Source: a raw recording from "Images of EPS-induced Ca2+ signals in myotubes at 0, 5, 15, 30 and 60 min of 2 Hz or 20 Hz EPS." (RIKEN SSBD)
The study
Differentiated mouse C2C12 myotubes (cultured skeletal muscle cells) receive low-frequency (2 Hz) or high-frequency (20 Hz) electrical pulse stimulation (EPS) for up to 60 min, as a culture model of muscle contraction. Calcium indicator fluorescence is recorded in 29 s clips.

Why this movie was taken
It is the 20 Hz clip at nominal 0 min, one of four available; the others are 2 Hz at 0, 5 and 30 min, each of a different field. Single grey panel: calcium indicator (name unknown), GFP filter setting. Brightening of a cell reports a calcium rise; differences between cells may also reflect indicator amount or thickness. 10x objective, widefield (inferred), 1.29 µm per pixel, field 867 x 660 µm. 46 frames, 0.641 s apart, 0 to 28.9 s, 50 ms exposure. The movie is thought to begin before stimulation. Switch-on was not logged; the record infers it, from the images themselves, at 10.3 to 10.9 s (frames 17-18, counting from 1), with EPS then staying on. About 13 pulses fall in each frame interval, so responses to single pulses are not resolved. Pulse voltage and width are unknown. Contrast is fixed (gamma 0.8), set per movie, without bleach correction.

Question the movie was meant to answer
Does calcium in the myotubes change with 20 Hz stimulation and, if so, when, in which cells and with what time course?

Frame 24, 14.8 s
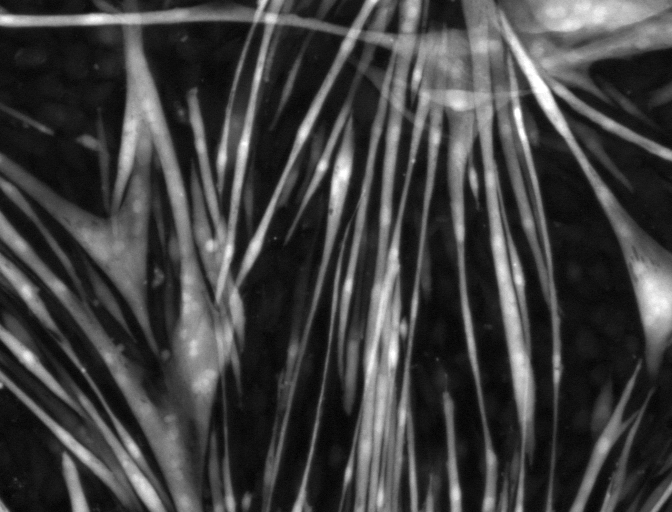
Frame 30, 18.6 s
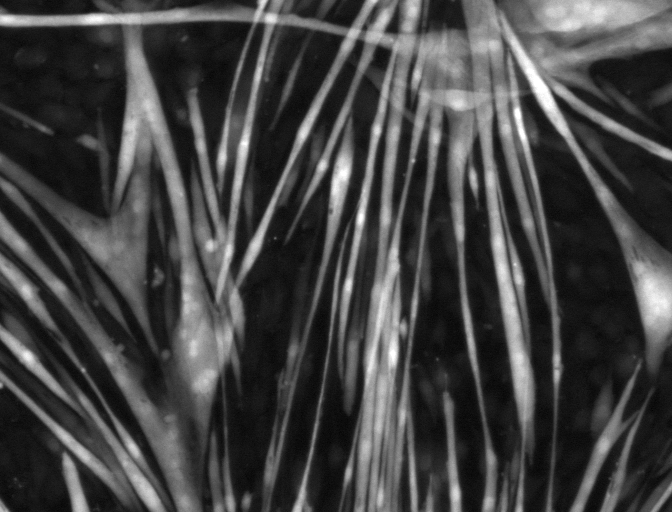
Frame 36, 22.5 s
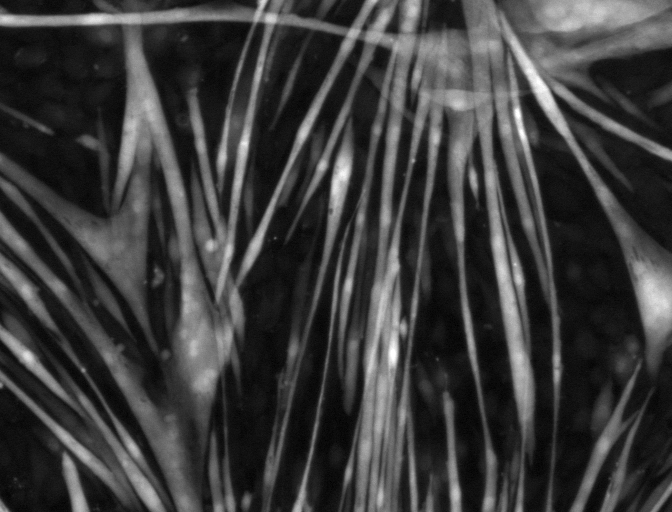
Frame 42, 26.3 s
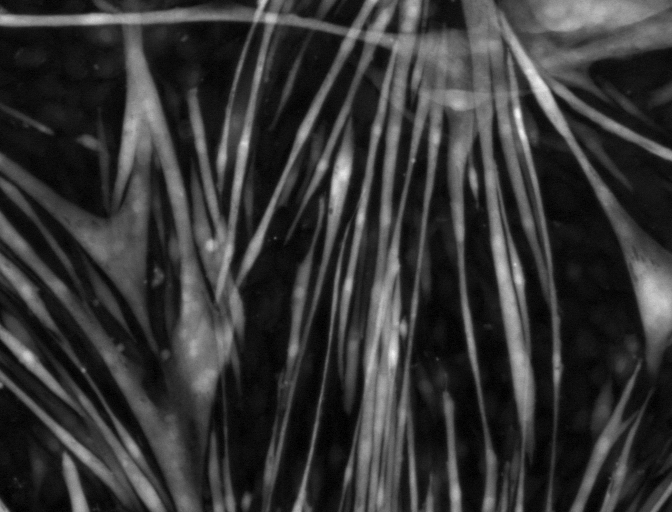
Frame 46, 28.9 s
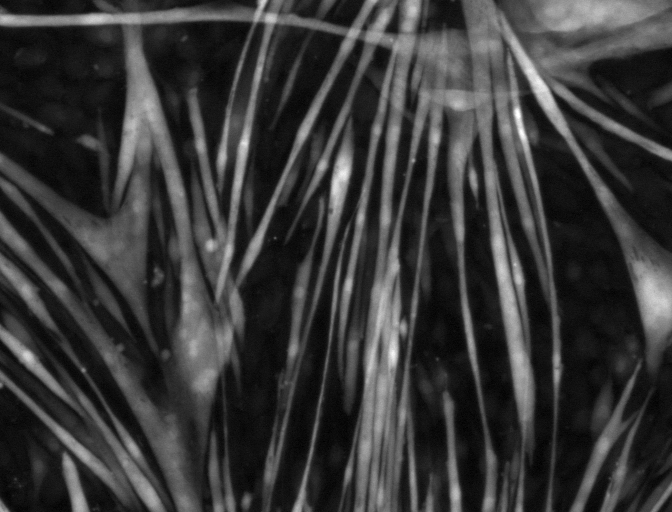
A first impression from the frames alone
A myotube joins about 12 s late, with some 200 µm rising together. Seen: the tube stays dim through about 230 presumed pulses, reaches about half its final level along its length by 23.1 s, then climbs to a plateau by about 25 s. No slow front is resolved. Known: depolarization fills C2C12 tubes far faster than diffusing calcium. Inference: threshold, excitability or electrical connection changed during stimulation. Potassium build-up, ATP signalling, or newly effective coupling to a neighbour are speculative causes. A late gain of function under constant pulses is not expected from simple fatigue.

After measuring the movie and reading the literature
A muscle cell answers stimulation twelve seconds late
During what is presumed to be steady 20-per-second electrical pulsing, one cultured muscle cell stayed dark for about 12 seconds and then lit up along 200 micrometres in about a second; three other stretches in the same field joined 2.5-5 seconds late, for reasons this film cannot show.

The tests that would show a mechanism (voltage, fast calcium imaging, repeated trains, coupling or ATP block) cannot be run on this film, and no other movie gives a clean repeat (0 of 3). What follows is one event in one field.

Most of the responding area lights up at once: 90% of 155,689 responding pixels are past half-level for good by frame 18. One tube does not. Its 210 µm body stays at a low, steady level for about 12 s, then goes from 12.9 to 48.8 between frames 36 and 37 and reaches about 70 by frame 40, seven times its silent level. The outline is visible before stimulation, the field is registered to 0.1 px, and neighbours do not step. The observation is real, and is seen in raw single frames.

Two refinements matter. The tube's lower end was bright from frame 18, and at frame 36 it shows the largest absolute precursor (59.5 against 47.5, SD 2.2), although the body creeps up too. At frame 37 the fill is not ordered by distance from that end. Calcium diffusion is too slow; a fast regenerative wave between frames is unlikely but not strictly excluded.

The tube is not the only late one. Of 4 late segments longer than 100 µm, three join at frames 22-25, two of them apparently arms of one branched myotube; a further tube flickers, with a dropout at frame 36. This suggests membranes near the limit of excitability, with the 12 s tube as the extreme. That is inference, at about 50%.

Several measurements do not favour it. Only 1 of the 4 is delayed by 12 s. The late tube fills less abruptly than on-time tubes, and tube (367,55) takes frames 24-30, between the step and the slow rises of small cells. The silent body dimmed by half at onset, unexplained. The late increment ends near y 355-360, where an active tube begins, so the lit lower end may be another cell overlapping in widefield, and the event a new electrical connection.

The nearest known paper that I opened, PMC4743112, shows adult fibres answering only locally when sodium-channel excitability is poor and uniformly when it returns. C2C12 tubes fill in under 25 ms once depolarisation propagates (PMC5593883). What is left as new is a late switch during a presumed steady train, without a deliberate change. The record has no paper text and the source paper was not found. I judge this a new case of a known kind, of moderate interest.

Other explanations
1. Late electrical coupling (gap junction or fusion pore) to the active tube at the lower end, about 22%. For: the increment ends where that tube begins and the precursor is largest there. Against: no lasting change in the lower tube; late arms also occur in what looks like one continuous branched tube (by eye). Dye mixing not testable.
2. ATP or IP3-type slow calcium signal, directly or as the modulator, about 13%. For: slow scattered rises in small cells C, D, H, A beginning at frames 27-35; tube (367,55), largest step 0.36 over frames 24-30, lies between the two kinds. Against: those small cells take 4-8 frames with largest step 0.15-0.26, while this tube takes 1-2 frames with step 0.65.
3. Propagating calcium-release wave, about 8%. For: precursor at the lower end. Against: at least about 150 µm/s and fill not ordered by distance. A fast wave between frames is not strictly excluded.
4. Unlogged change in pulse strength, about 3%. Against: on-time tubes and neighbours do not step up at frame 37. A single tube right at threshold would still be sensitive to a small change, and the flickering tube drops at frame 36, one frame before.
5. Focus, sliding or spill-over, about 2%. Against: shift at most 0.1 px, outline visible before stimulation, neighbours unchanged.

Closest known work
NEAREST, opened in passages: PMC4743112. Adult mouse fibres responding only locally at one end to field stimulation; TTX or sodium removal converts uniform to local, and sodium return restores uniform. Same: local versus whole-cell response set by excitability. Differs, and left as new: conversion without any deliberate change, late in a steady train, in a C2C12 tube (1 event here, and the local end may be another cell).
PMC5593883 (passages opened): C2C12, local optogenetic stimulus, whole-cell calcium in under 25 ms above a threshold light power; calcium uncaging stays within 20 µm. Differs: no late recruitment in the passages read.
PMC3534077 (passages opened): C2C12 EPS at 1 Hz, about 80% of tubes contract, calcium at 5 arbitrary points. Differs: no per-tube latency in the passages read.
PMC8730720 (passages opened): sudden failure of calcium transients over a narrow voltage range, the opposite direction. Its reference list names Overgaard & Nielsen 2001, activity-induced recovery of excitability in K+-depressed soleus, seen only as a title.
PMC4460042 (passages opened): 20 Hz stimulation and ATP in adult fibres; cites slow calcium signals after tetanic stimulation in myotubes (PMC1304170, tried at a check, not open).
PMC4827232 (abstract only): ATP release and slow calcium transients.

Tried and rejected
Saturation, duplicate frames, drift and focus rejected; spill-over rejected. Could processing have made it? The frames are single widefield images, with no projection and no frame averaging in the event itself: the step is visible in raw frames 36-37, and one fixed contrast applies throughout. But widefield sums light through depth, so two overlapping cells could look like one tube with a bright end; this affects the 'local response' reading, not the step. Gamma was inverted, so ratios depend on the stated 0.8. The background strip at the upper tip (y 200-215) crosses a bright tube; its negative values and z 4.1 in a check were discarded. A first step detector gave many hits at frames 20-25, partly contraction-like changes at onset, replaced by the join map of a check. Not run: a search on excitability gain during trains (35 had no searches left), so absence in print is not established; inspection of the 2 Hz 30 min pixels.

